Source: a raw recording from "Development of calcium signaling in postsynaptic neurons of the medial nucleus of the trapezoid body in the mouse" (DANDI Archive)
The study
The MNTB is an auditory brainstem relay of glycinergic neurons, each driven by a giant glutamatergic synapse, the calyx of Held. The authors imaged calcium in slices from mice aged one day to three weeks (hearing starts at about day 12) during receptor agonists or trains of electrical stimuli.

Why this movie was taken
It is one of many recordings made to compare receptors and ages, not chosen for what it shows. DHPG, an agonist of group I metabotropic glutamate receptors, was applied to a slice from a female mouse, postnatal day 21 (its analysis file says 14). Application time and dose are not stored. Left: widefield GCaMP fluorescence (brighter when calcium rises), fixed contrast, not bleach-corrected. Right: dF/F against the first 40 s, roughly bleach-corrected and smoothed; black -8.3%, dark grey no change, white +24.8%. Background is not subtracted and motion not corrected: paired light and dark edges suggest movement, slowly darkening cells may be bleaching, and bands or uniform shifts may be optical. 100 frames, about 6 s apart, 0 to 594.9 s; every second raw frame, pixels binned 4x4. Scale not recorded; view may be rotated or mirrored.

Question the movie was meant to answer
Does calcium in MNTB neurons at this age change when DHPG is applied, and if so when and in which cells?

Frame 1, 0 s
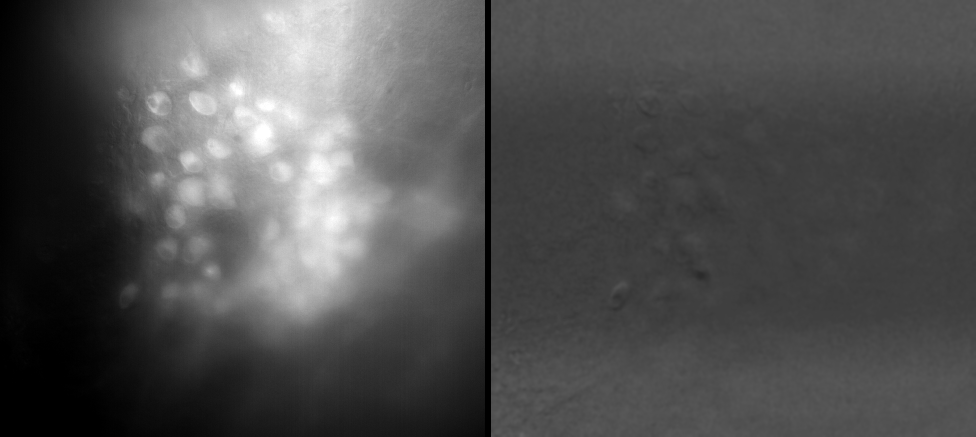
The cells here are principal neurons of the MNTB, seen as a cluster of rounded GCaMP-filled bodies. Some have a dimmer centre inside a brighter rim, probably because the indicator is largely kept out of the nucleus. The sharp cells lie in the focal plane, while the hazy mass beside them is probably more neurons and neuropil out of focus.

In life, each neuron is driven mainly by one calyx of Held, whose glutamate opens AMPA receptors and triggers precisely timed spikes. The neuron turns these into glycinergic inhibition of other auditory nuclei. DHPG sidesteps fast transmission: in other neurons, group I mGluRs act through Gq and phospholipase C to make IP3, which releases calcium from the endoplasmic reticulum, sometimes followed by calcium entry. The test is whether neurons well past hearing onset still have this pathway.

For now the neurons appear to be at rest, with no cell body standing out as a calcium rise in dF/F. The outlying cell at the edge of the cluster has paired light and dark edges, which fit slight tissue movement, and the broad bands cross cells and empty tissue alike. Raw brightness differs between neurons, but it mixes expression, depth and resting calcium, so it does not rank their activity.

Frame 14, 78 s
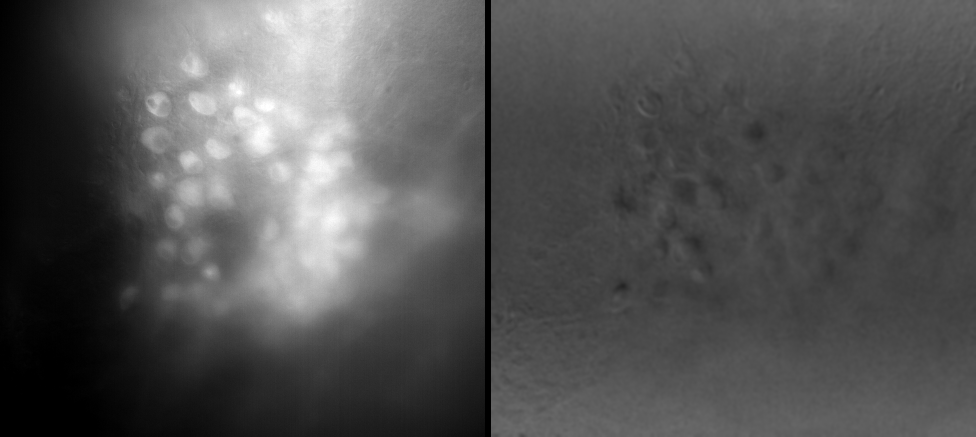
The MNTB neurons still show no calcium rise: up to 78 s, no cell body brightens as a whole in dF/F, as IP3-driven store release would make it do. Because the application time is unknown, this could mean that DHPG has not yet reached the cells or that these neurons are not responding to it.

Instead, several cell bodies, including one near the brightest neurons and one in the middle of the cluster, become slightly darker than the tissue around them. The change starts around 36 s and deepens gradually, without a sharp onset. GCaMP in these cells is probably bleaching faster than the rough correction allows for, though a small fall in resting calcium or a focus change could look the same.

The tissue is also drifting: the outlying cell is now dark on one side and light on the other, and many neurons carry similar paired edges. Their bright crescents are therefore not evidence of local calcium release.

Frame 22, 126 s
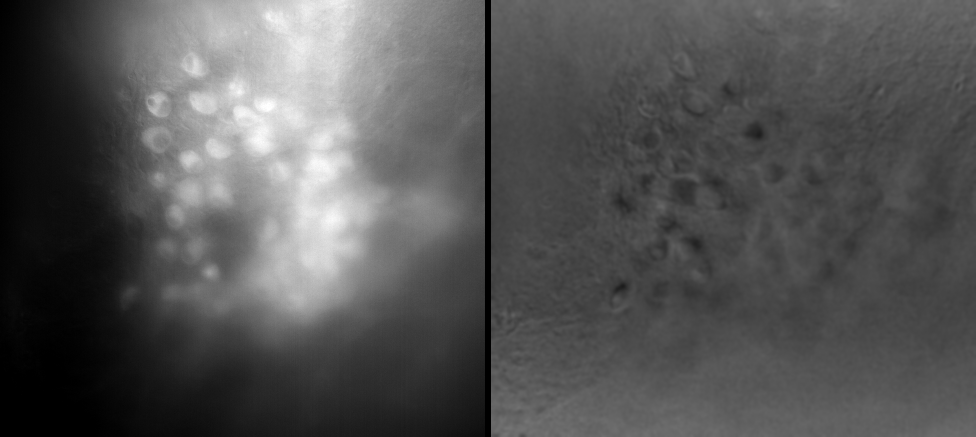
The MNTB neurons still show no clear calcium rise up to 126 s: no cell body brightens as a whole in dF/F. Either DHPG has not reached them yet, or it is not raising somatic calcium enough to see here.

The cell near the brightest neurons and the one in the middle of the cluster keep darkening slowly, with no step that would mark a drug effect. This still fits bleaching better than an active fall in calcium.

The one abrupt change comes between 120 and 126 s, when several sharply focused neurons gain thin light and dark outlines and the outlying cell's paired edges strengthen. The texture of tissue beyond the cluster sharpens too, so the slice probably shifted or changed focus slightly. A solution change could cause this, but that is a guess. If calcium release is starting in the outlined neurons, their whole bodies should brighten in the coming frames, without matching dark edges.

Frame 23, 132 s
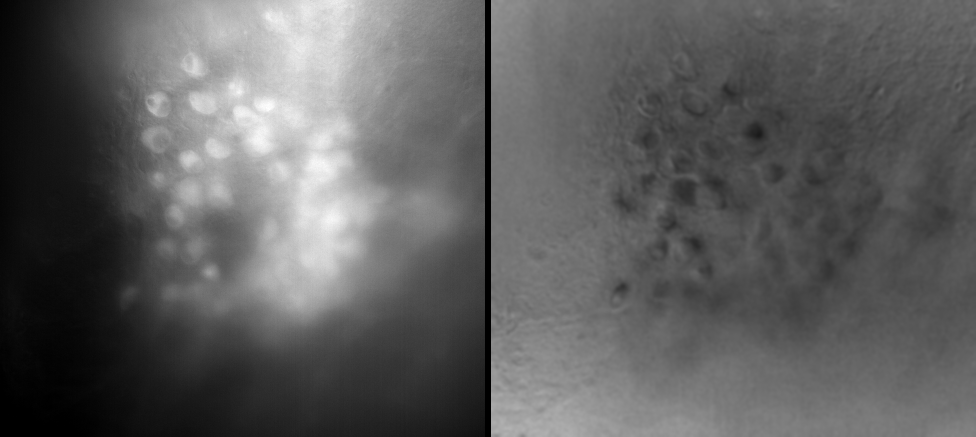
The MNTB neurons still show no DHPG-evoked calcium rise at 132 s. The cells that gained outlines at 126 s have not brightened as whole bodies, which favours the earlier reading of a slice shift or focus change over the start of store release.

What rises within this single 6 s step is fluorescence in the dim tissue around the nucleus, by about 6% on the outlying cell's side and less elsewhere. Over the bright, densely packed neurons it does not rise at all. The unevenness is present in absolute fluorescence and not only in dF/F, so an equal veil of light over the whole field would not produce it. Stray light or a bath change acting mainly on one side could, and so could a diffuse calcium rise in out-of-focus processes or glia there. A jump this abrupt, over smooth tissue with no cell outlines, probably reflects a change in the bath or optics more than cellular signalling, but the frames do not settle it.

The neurons stand out darker mainly by contrast, which is not evidence that their calcium suddenly fell. From here, a real response has to appear as a cell body brightening relative to its surroundings.

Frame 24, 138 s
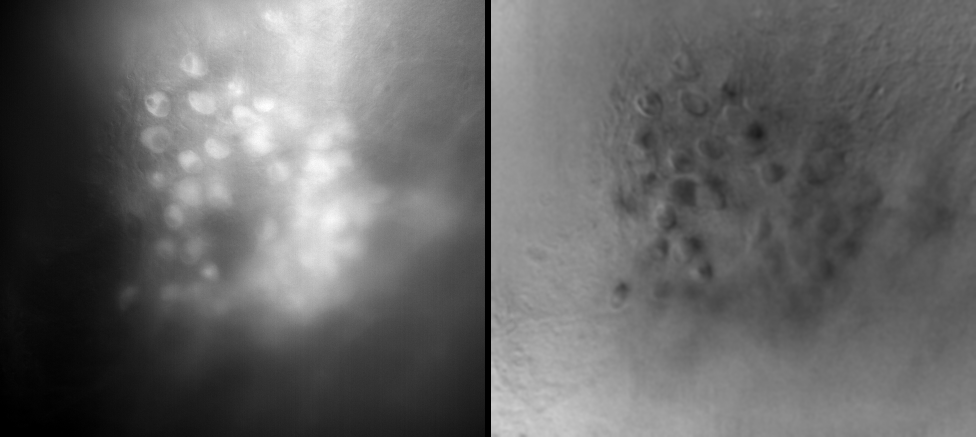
The MNTB neurons still show no DHPG-evoked calcium rise at 138 s. No cell body brightens as a whole relative to its surroundings, and the cells that had been darkening stay dark. A neuron near the cluster's margin now has a light rim on one side and a darker interior, and the outlying cell keeps its unequal halves. The slice is moving sideways faster than before, so both fit continued displacement or refocusing better than local store release.

The diffuse rise around the nucleus continues for a second step, so it is not a one-frame flicker. It reaches about 10% in the dim tissue on the outlying cell's side and is nearly absent over the bright neurons, again in absolute fluorescence as well as in dF/F. That unevenness rules out a uniform veil of light, but leaves one-sided stray light, a bath change or weak calcium signals from blurred tissue. Movement and the diffuse rise beginning together would fit fluid exchange during drug delivery, but this does not establish that DHPG has reached the neurons.

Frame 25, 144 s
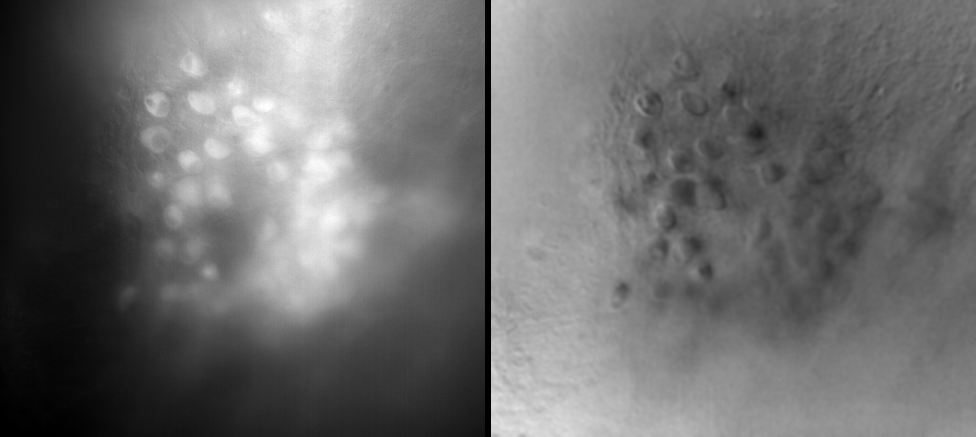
The MNTB neurons still show no DHPG-evoked calcium rise at 144 s. The cell bodies, including the two that darkened earliest, remain darker than their surroundings, and none brightens as a whole. The outlying cell keeps its dark and light halves while the slice goes on moving sideways, more slowly than in the previous step; the total displacement is still only a small fraction of a cell's width.

The diffuse rise continues for a third step, to about 12% in the dim tissue on the outlying cell's side and little on the opposite side. Its growth is already slowing, as a bath filling with new solution might show. Calcium-dependent light from deeper neurons should be strongest around the dense cluster and fade outward, whereas this signal is smooth and greatest away from it. A bath or stray-light effect therefore remains more likely than neuronal calcium, although diffuse calcium in neuropil or glia on that side cannot be excluded. Whether DHPG has reached the neurons is still unknown.

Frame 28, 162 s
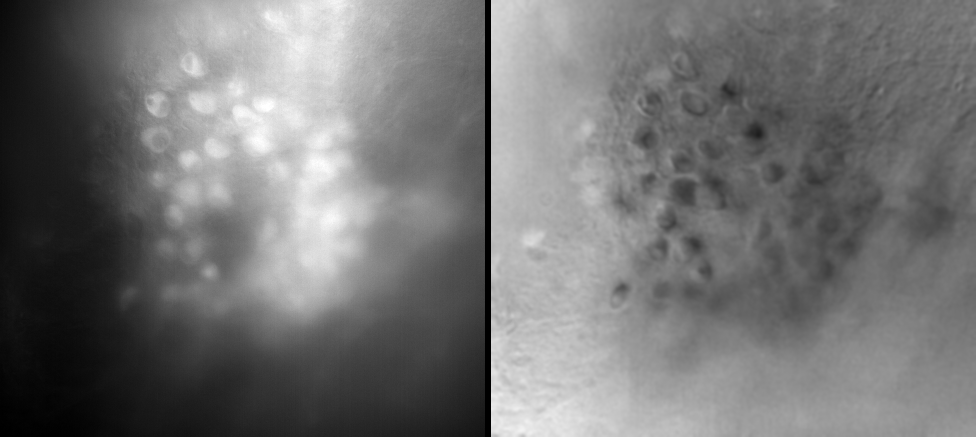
The first convincing local calcium rise begins, in structures beside and between the sharply focused principal neurons rather than in those neurons themselves. One isolated, roughly cell-sized structure and several blurred patches along the adjacent margin of the cluster start to stand out between 144 and 150 s, are clear by 156 s and are still strengthening at 162 s. Two more patches among the upper neurons rise with them; they look fainter only because they lie in brighter haze, and their absolute increase is at least as large.

Each brightens in place as a whole patch. The isolated one has a dark partner that deepens too, but by less than half as much, and the patches keep growing while the slice's sideways shift starts to reverse. Displacement therefore does not explain them.

The gradual rise over more than 10 s fits mGluR-driven IP3 release from stores, probably marking DHPG's arrival, though spontaneous activity is possible. The responders may be deeper or dimly labelled neurons, neuronal processes, or glia if these express GCaMP; astrocytes elsewhere in the brain commonly carry group I mGluRs (PMC4634333).

The sharply focused MNTB neurons mostly stay dark, with no whole-body rise.

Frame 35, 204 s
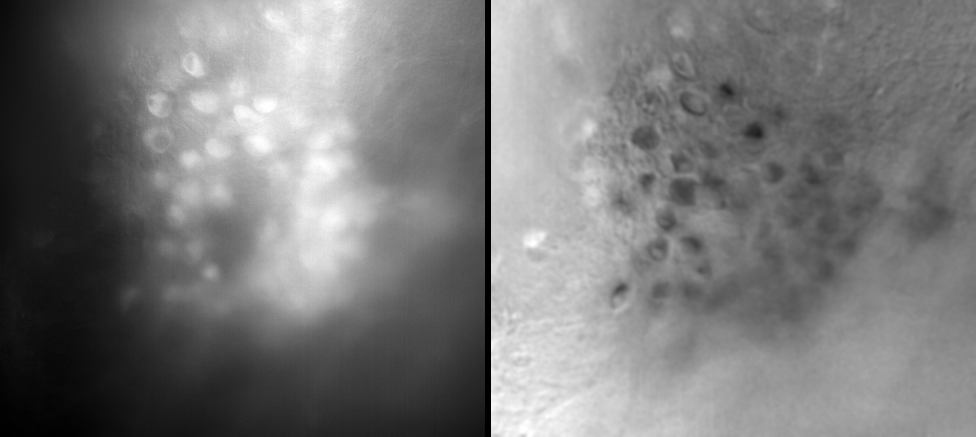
The structures beside the nucleus hold their calcium rise instead of recovering. The isolated one strengthens until about 192 s, to roughly 6% above its immediate surroundings, then changes little. The blurred patches along the cluster margin and among the upper neurons stay raised and are still growing slowly. All remain distinct when the whole field dims briefly at 168 s, so they are not simply following the background.

A signal lasting over 40 s fits continued group I mGluR activation, with store release probably followed by calcium entry, though these frames cannot separate the two. Movement explains it poorly: by 204 s the slice has slid back sideways almost exactly to its starting place, yet the patches are near their strongest.

The sharply focused principal neurons still show no whole-body rise. They blur and lose contrast faster than before between 126 and 204 s, and one near the margin changes from outlined to more evenly dark, so the focal plane is probably shifting while bleaching continues. That loss could hide a small somatic response.

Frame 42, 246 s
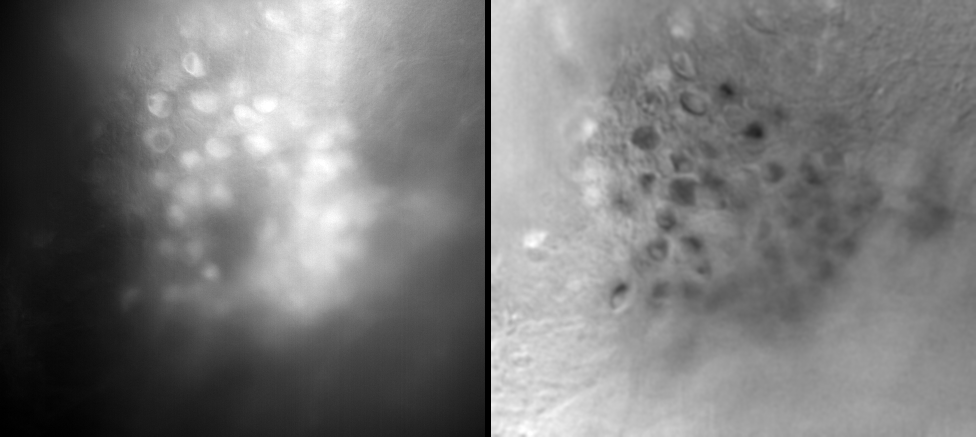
The system holds nearly steady. The isolated structure beside the nucleus stays at its plateau from 204 to 246 s, while the margin patches and the one nearest the top of the upper cluster creep up by another tenth or so. There is no recovery, oscillation or spread, and the sharply focused principal neurons still show no whole-body calcium rise. The darkest cells barely deepen further, so their loss of signal has slowed or is now balanced by the bleach correction.

The plateau fits lasting group I mGluR activation, in which calcium entry and continued release balance its removal. A sideways shift cannot produce it, because the slice lies almost exactly where it started throughout this interval. The focus did change between 126 and 204 s and has not returned, so the unequal halves of the outlying cell and the isolated structure's faint dark partner probably record that. A structure brought into focus would also look constant, so a later decline in the patches without another focus change would favour calcium. The arrival of DHPG is still inferred and not seen.

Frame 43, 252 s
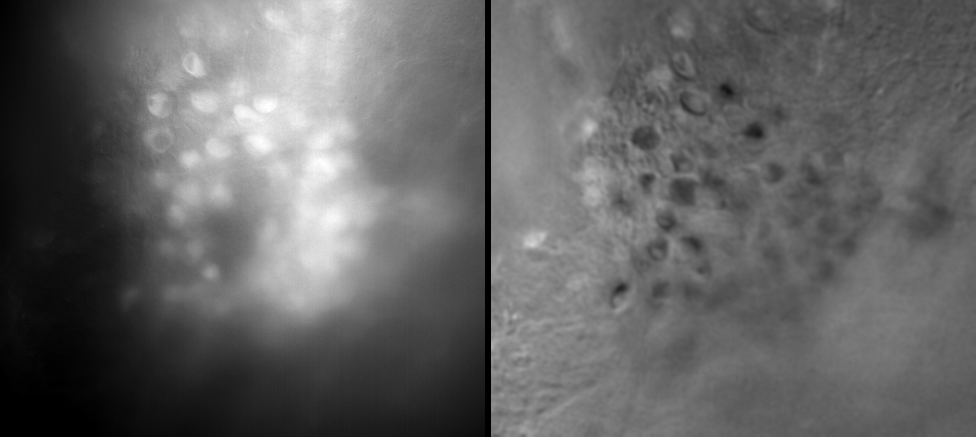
The diffuse signal around the nucleus, raised since 132 s, is now collapsing, while the patches beside the nucleus keep their own calcium rise. In the dim tissue on the outlying cell's side it drops from about 16% above baseline at 240 s to 9% at 252 s, and it changes little over the bright neurons. This is the 132 to 144 s rise run backwards, so whatever came on then is probably going off. Solution being exchanged out again would fit, though the frames do not report it. The 252 s frame also carries an ordinary flicker of illumination, which dims two opposite edges of the field in bands.

The isolated structure, the margin patches and the upper patches dim with their surroundings but stand out from them as strongly as before, so local calcium removal has not yet begun. If DHPG is leaving, the cells lag behind it, as expected for a receptor pathway with stores and pumps between agonist and calcium. The slice is still at its starting position sideways; only its focus differs. The principal neurons look less dark by contrast, but none brightens as a whole body.

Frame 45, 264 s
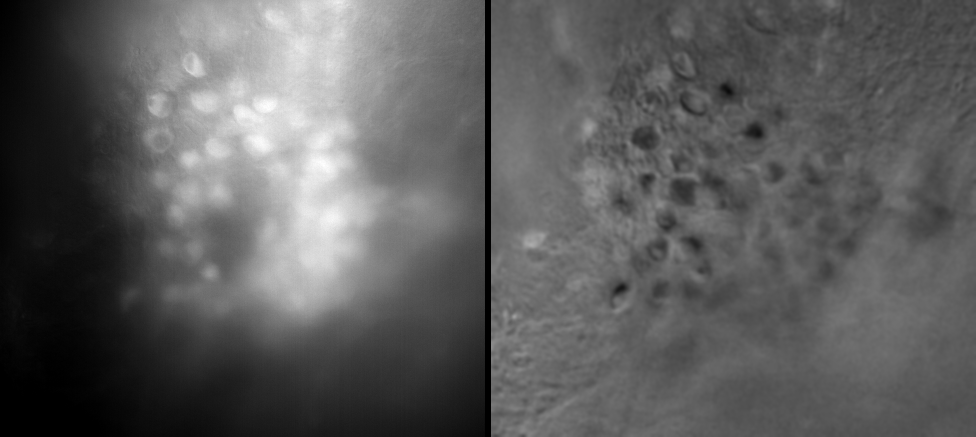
The structures beside the nucleus are beginning to lose their calcium signal. The isolated structure and the small margin patch keep about four-fifths of their excess over adjacent tissue at 264 s, the broad margin patch and the one nearest the top of the upper cluster about 70%, with fading clear in all of them by 258 s. The diffuse signal around the nucleus goes on falling too, and the illumination flickers again at 264 s, but neither should reduce the patches' contrast with tissue right beside them.

The slice has hardly moved and its focus has not visibly returned, since the outlying cell's unequal halves and the isolated structure's faint dark partner persist. This is the local decline that the 246 s note said would favour calcium, and several separate structures show it together. Pumps and exchangers are probably now outpacing release and entry, through DHPG washout or receptor desensitization.

The sharply focused principal neurons still show no whole-body rise, and the darkest remain dark.

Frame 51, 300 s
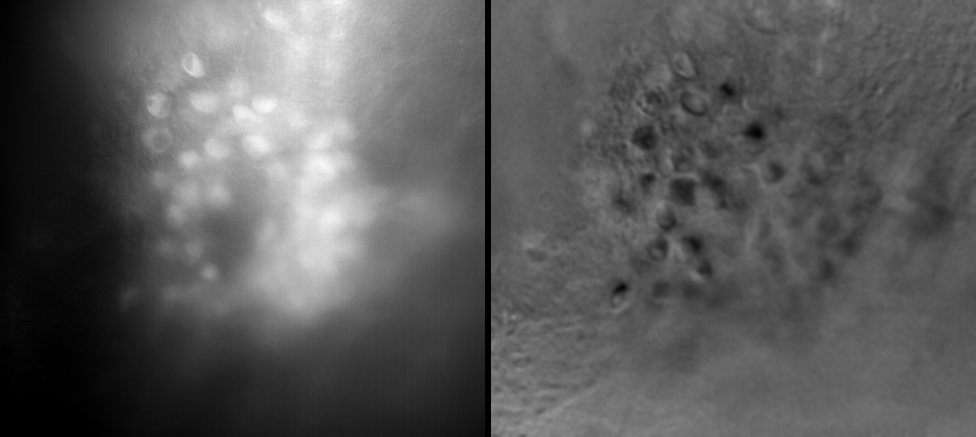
The structures beside the nucleus lose more than half of their raised calcium signal. The isolated one fades fastest between about 258 and 276 s and keeps roughly two-fifths of its plateau at 300 s. The broad margin patch and the patch nearest the top of the upper cluster are down to about a third, while the small patch at the upper margin keeps about half. The recovery is therefore shared but incomplete.

The slice starts to drift sideways again only late in this interval, after most of the fading, and the outlying cell's unequal halves and the isolated structure's dark partner persist. Movement back therefore does not explain the loss, and a calcium response is now likely.

A rise over tens of seconds, a plateau of well over a minute and a slow shared recovery would fit a brief DHPG application, with pumps and exchangers clearing calcium as the agonist washes out. The diffuse signal came on and went off about 20 to 40 s ahead of the patches, as a bath change leading a cellular response would, but without the application time the link to DHPG is inferred. Receptor desensitization or store depletion could also end it. The sharply focused principal neurons still show no whole-body rise.

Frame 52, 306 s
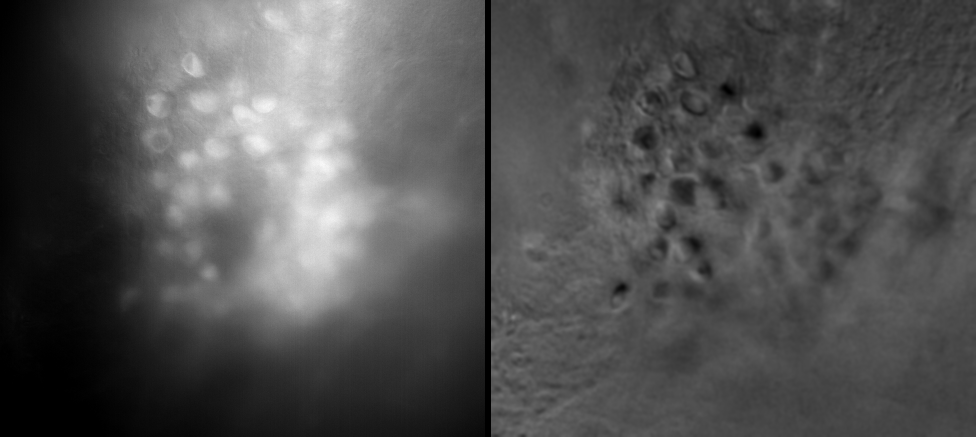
The MNTB neurons and the structures beside the nucleus show no separate calcium change between 300 and 306 s. Instead, dF/F falls in one 6 s step along two opposite edges of the field, in bands that cross bright and dim tissue alike, and hardly at all through the middle. Calcium removal would follow individual cells, so this is a flicker of illumination. It also differs from the slower fall in diffuse signal after 240 s, which was greatest in the dim tissue on the outlying cell's side.

The isolated structure and the margin patches still stand out faintly from their surroundings, so their recovery remains incomplete, and this step should not be counted as part of it. The outlying cell's dark and light halves and the paired edges of neighbouring neurons look unchanged, with only slight sideways drift. The principal neurons keep their dark bodies and none brightens as a whole, so there is still no sign of a somatic DHPG response in them.

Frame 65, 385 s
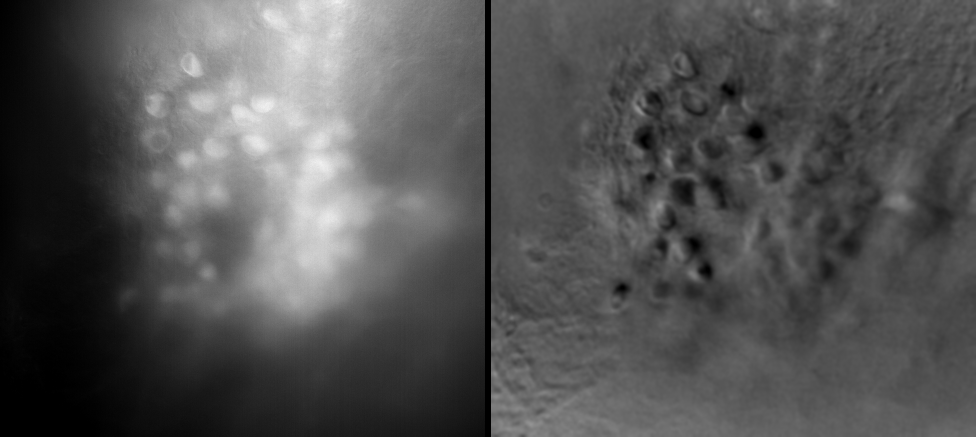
A weakly fluorescent, probably cell-sized structure on the side of the cluster opposite the outlying cell begins a late calcium rise. Its excess over adjacent tissue climbs in two stages, at about 312 to 324 s and 349 to 367 s, peaks near 367 s and is slightly lower by 385 s, while the field-wide flicker comes and goes. The increase is only about 2% of its fluorescence, but it stays confined to this structure, and the dark area beside it hardly deepens. Sideways drift is smooth over this time and shows no matching stages, so a calcium rise is probable. The structure's raw signal also looks more compact, so refocusing could contribute.

The first responders do not join it; the isolated structure near the outlying cell and the small margin patch keep fading slowly, and the broad margin patch stays low. If DHPG caused the earlier response, a single washout does not easily explain this second one. Slower access, delayed signalling or spontaneous activity in a different cell or process are possible.

The principal neurons still show no whole-body rise. Several in the lower cluster darken further, some with stronger light edges, which fits continued bleaching plus drift.

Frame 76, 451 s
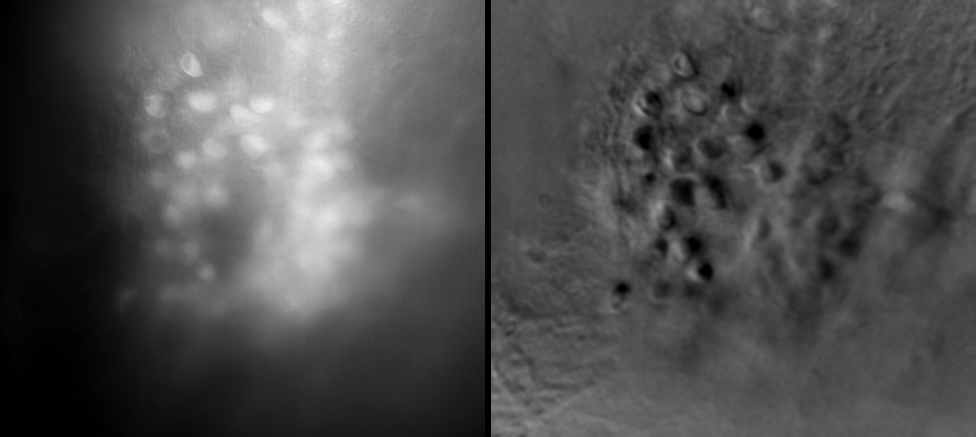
One sharply focused principal neuron in the upper cluster probably has a somatic calcium rise. Its body brightens abruptly between 403 and 409 s, steps up again near 427 s, peaks at about 439 s and is still near its peak at 451 s. The increase fills the cell in place and reaches about 3% of its fluorescence, or roughly two-fifths of its excess over the surrounding haze, and no nearby neuron changes with it. The slice drifts smoothly through this time, and a shift or refocus sudden enough to do this should have altered the neighbours too. Because it is one cell, more than 100 s after the first structures faded, spontaneous spiking that opens calcium channels, or a local store release, fits better than a shared DHPG response; the cause is a guess.

The late structure opposite the outlying cell has passed its peak and has lost roughly two-fifths of its rise by 451 s, which favours a transient calcium signal over a lasting shift. The first responders do not restart.

Most other neurons stay dark with paired edges, and a few in the lower cluster darken a little more, consistent with continued bleaching and drift. There is still no shared somatic response.

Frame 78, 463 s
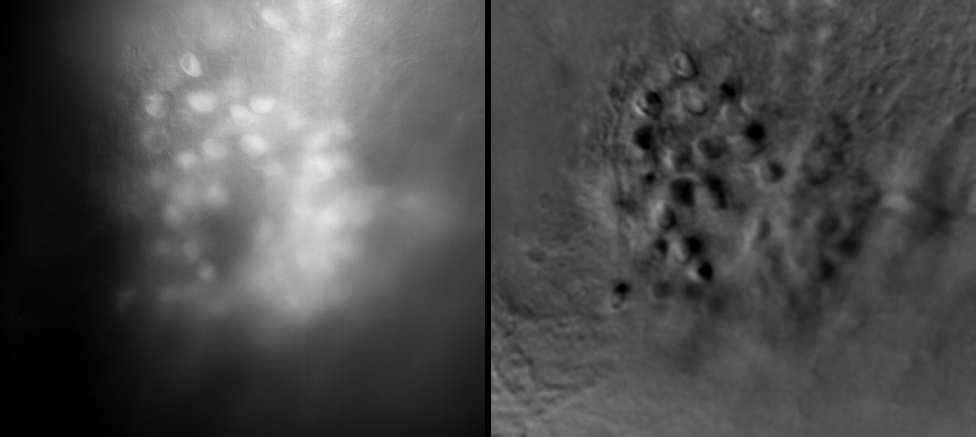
The upper-cluster neuron that brightened after 403 s stays raised, and its signal only just begins to ease between 451 and 463 s. Slow removal by pumps and exchangers would look like this, but the change is still small. Its neighbours keep their dark bodies and paired edges, so the raised state belongs to this cell.

The field darkens at 457 s and largely recovers by 463 s. The darkening lies in bands along two opposite edges, so it is fluctuating illumination and not calcium removal, which should follow individual cells.

The late structure opposite the outlying cell dims with its surroundings and also loses a little of its own excess, ending at about half of its peak rise. It still stands out beside its dark neighbour. The other principal neurons and the first responders show no new change.

